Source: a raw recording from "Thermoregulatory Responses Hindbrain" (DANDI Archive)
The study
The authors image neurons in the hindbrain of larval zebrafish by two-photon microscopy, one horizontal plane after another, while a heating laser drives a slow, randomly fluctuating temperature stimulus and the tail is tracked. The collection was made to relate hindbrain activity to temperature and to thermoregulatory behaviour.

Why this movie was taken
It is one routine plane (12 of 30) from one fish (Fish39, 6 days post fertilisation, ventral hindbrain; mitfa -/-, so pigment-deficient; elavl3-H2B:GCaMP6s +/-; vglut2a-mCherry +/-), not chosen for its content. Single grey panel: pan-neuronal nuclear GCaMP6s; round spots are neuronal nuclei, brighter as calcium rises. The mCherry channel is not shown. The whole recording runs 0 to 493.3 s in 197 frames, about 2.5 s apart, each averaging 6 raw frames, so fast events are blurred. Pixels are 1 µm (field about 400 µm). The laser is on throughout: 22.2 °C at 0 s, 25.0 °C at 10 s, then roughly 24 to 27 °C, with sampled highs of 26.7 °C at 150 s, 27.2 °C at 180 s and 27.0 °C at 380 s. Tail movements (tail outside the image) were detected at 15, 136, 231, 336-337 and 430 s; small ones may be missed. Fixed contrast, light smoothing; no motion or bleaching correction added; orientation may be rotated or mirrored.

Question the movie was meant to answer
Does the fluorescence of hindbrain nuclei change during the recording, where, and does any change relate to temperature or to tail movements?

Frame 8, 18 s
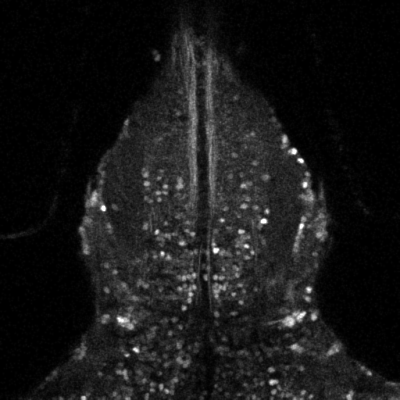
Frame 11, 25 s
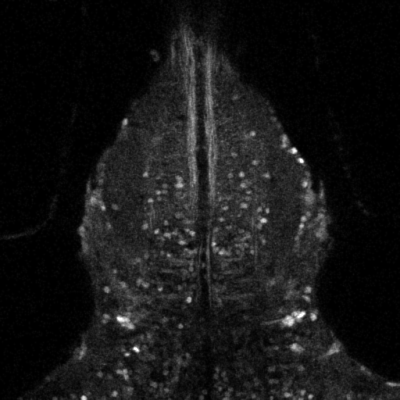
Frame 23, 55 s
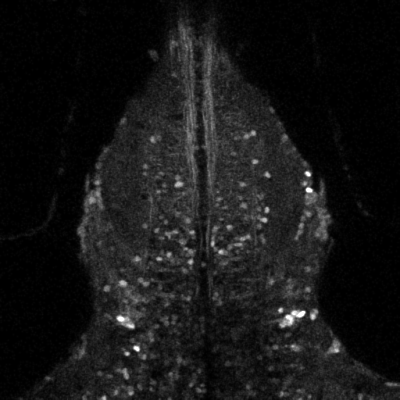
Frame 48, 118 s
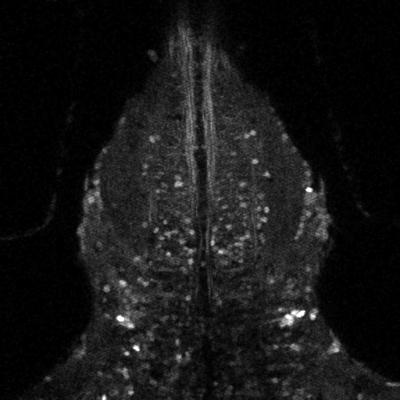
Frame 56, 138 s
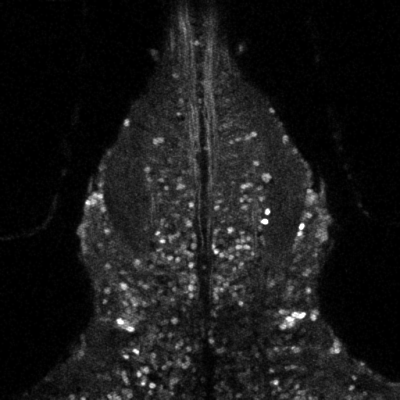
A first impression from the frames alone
Lateralised recruitment comes in runs: one side for two swims, the other side for two, then both. The lateral medial cell on the trio's side is intense after the 15 and 136 s swims. Its near-mirror counterpart is intense after 231 and 336 s, and both light up after 430 s. The order is more informative than selectivity alone, because it suggests a side preference lasting across swims about 100 s apart. Other larvae have hindbrain neurons active on the side of a turn (PMC4841782), so turn direction with a persistent state is plausible (inference). An edge nucleus opposite the trio is also bright at 18 s, when its medial neighbour is quiet, so the sides are not strict modules.

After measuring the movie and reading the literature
Opposed swim neurons, but no proven side streak
In one young zebrafish, two hindbrain neurons on opposite sides responded to different swims in the order right, right, left, left, both, but four one-sided swims cannot show a lasting side preference, turn direction was never measured, and the right cell also lit up alone in the middle of the supposed left run.

The deciding tests, signed tail angle for each swim and the same fish's other planes, could not be run. Turn direction is therefore untested here.

The reader saw correctly. In one fish, two hindbrain nuclei on opposite sides follow the stated order in five of five swims. The right one rises after the swims at 15 and 136 s (dF/F about 1.2) and not after 231 or 336 s; the left one does the reverse (about 0, 0.3, 1.8, 2.0); both rise after 430 s. Twelve of about 100 swim cells share the first pattern, ten on the right; five share the second, three or four on the left depending on the midline. The left edge nucleus bright at 18 s responds to every swim.

Focus matters once. The plane wobbled slowly and the left cell follows it (r = -0.82; right cell -0.06). At 136 s the left cell had lost more than half its signal above background, so its silence then is doubtful. Averaging six frames cannot produce on-off selectivity, and there is no projection. Excerpting one plane with five swims does limit the claim.

The lasting side preference does not hold up. Two and two fall into two runs in one third of orders. The right cell also fires at 287-299 s, inside the left run, with no detected tail movement, no image jolt and no midline swim activity. Both cells are at baseline between swims. None of five other fish shows a mirror pair in a two-then-two order (0 of 50 windows); laterality is correlated between successive swims in one of five (p 0.04, uncorrected).

The likely explanation is cells tuned to turn direction or bout type, both recruited in a less one-sided swim (inference). Several results weaken the direction part: mirror placement is not beyond chance among selected cells (P 0.29), opposed pairs are no commoner at mirror sites, mirror pairs are rare in other fish, and swim 1 resembles swims 3 and 4 about as well as it resembles swim 2. Published cells behave this way, silent in turns to the other side and weak in forward swims (PMC3752323), and the data's own paper maps direction-encoding hindbrain neurons (PMC10310322). Known same-side streaks average about 6 s (PMC4841782) and shorten with warming, though lasting individual biases exist elsewhere.

What remains is one lone event in one cell, and 8 of 100 swim cells show comparable off-swim events. The raw tail angle near 290 s would check it.

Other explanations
1. Persistent side state over about 100 s (the reader's view), about 8%. For: 2 of 2 one-sided swims each way in order; lasting turn biases exist in dark circling (PMC8685292); one of five other fish has lag-1 0.48, p 0.04 uncorrected. Against: as above. Test needed: side sequence over 30 planes; not runnable.
2. Bout type or vigour without side, about 20%. For: swims 3 and 4 are alike (r 0.87) and smaller on the right, swims 1 and 2 agree only 0.47, and swim 1 resembles swims 3 and 4 nearly as well (0.37, 0.46); cells of each type lie on both sides. Against: 10 of 12 of one type on one side. Test needed: tail kinematics; not runnable.
3. Coincidence among selected cells (no real direction or bout tuning), about 7%. For: mirror-pair count P 0.29, five swims only. Against: near-silence versus 10-16 SD responses, and 12 + 5 cells for this split against 0 and 1 for the other splits.
4. Focus, about 3%. For: wobble, left cell dependence, shifted plane at swim 2. Against: right cell independent; swims 1, 3 and 4 in similar planes (r 0.95-0.98); silent cells still visible then.
5. Temperature, about 2%. Interpolated 24.9, 25.8, 25.4, 26.0, 25.7 C at swims 1-5, no side split; off-swim correlation -0.26 (left, likely through focus) and -0.03 (right).
Could the processing make it? Averaging six raw frames (2.5 s) blurs timing but cannot turn a response on for one swim and off for the next. It is one optical plane, no projection. The excerpt matters more: one of 30 planes with five swims leaves the order at chance level.

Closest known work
Nearest: PMC3752323 (opened): ventromedial hindbrain spinal projection neurons (RoV3, MiV1, MiV2) silent in contralateral turns, weak in forward swims, graded with ipsilateral turn strength. Same: one-side and both-sides recruitment. Differs: fictive swims, cell identity and direction measured. Left as new: nothing demonstrated beyond one unexplained lone event.
PMC10310322 (opened): same data; direction-encoding hindbrain neurons; order not in the passages read.
PMC4841782 (opened): same-side turn streaks, about 6 s on average and longer at times; ARTR in rhombomeres 2-3, active on the turn side, decays over 5-10 s. Differs: time scale; cells here are quiet between swims.
PMC8456632 and PMC10171858 (opened): side persistence shortens with warming; flip probability per bout 0.22 at 18 C to 0.45 at 33 C.
PMC12803470 (opened): left, right and balanced ARTR states, period tens of seconds.
PMC11968878 (opened): sparse paired steering neurons, H2B-GCaMP6s.
PMC3674334 (opened): laterally selective hindbrain activity in optomotor swimming.
PMC8685292 (opened): individual turn bias lasting days in dark circling.

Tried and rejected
Population laterality in the main movie: z 2.0, 1.0, -2.5, -1.6, 0.1, same order but weak; lag-1 0.21, p 0.19. SVD of swim responses in two other fish gave no left-right axis. Opposed pairs at mirror sites 12.2% against 14.2% overall. Mirror-pair count against shuffled labels P 0.29. Side counts of the smaller cell group change with the assumed midline. A check was a failed script. Signed tail angles and adjacent planes could not be tested.

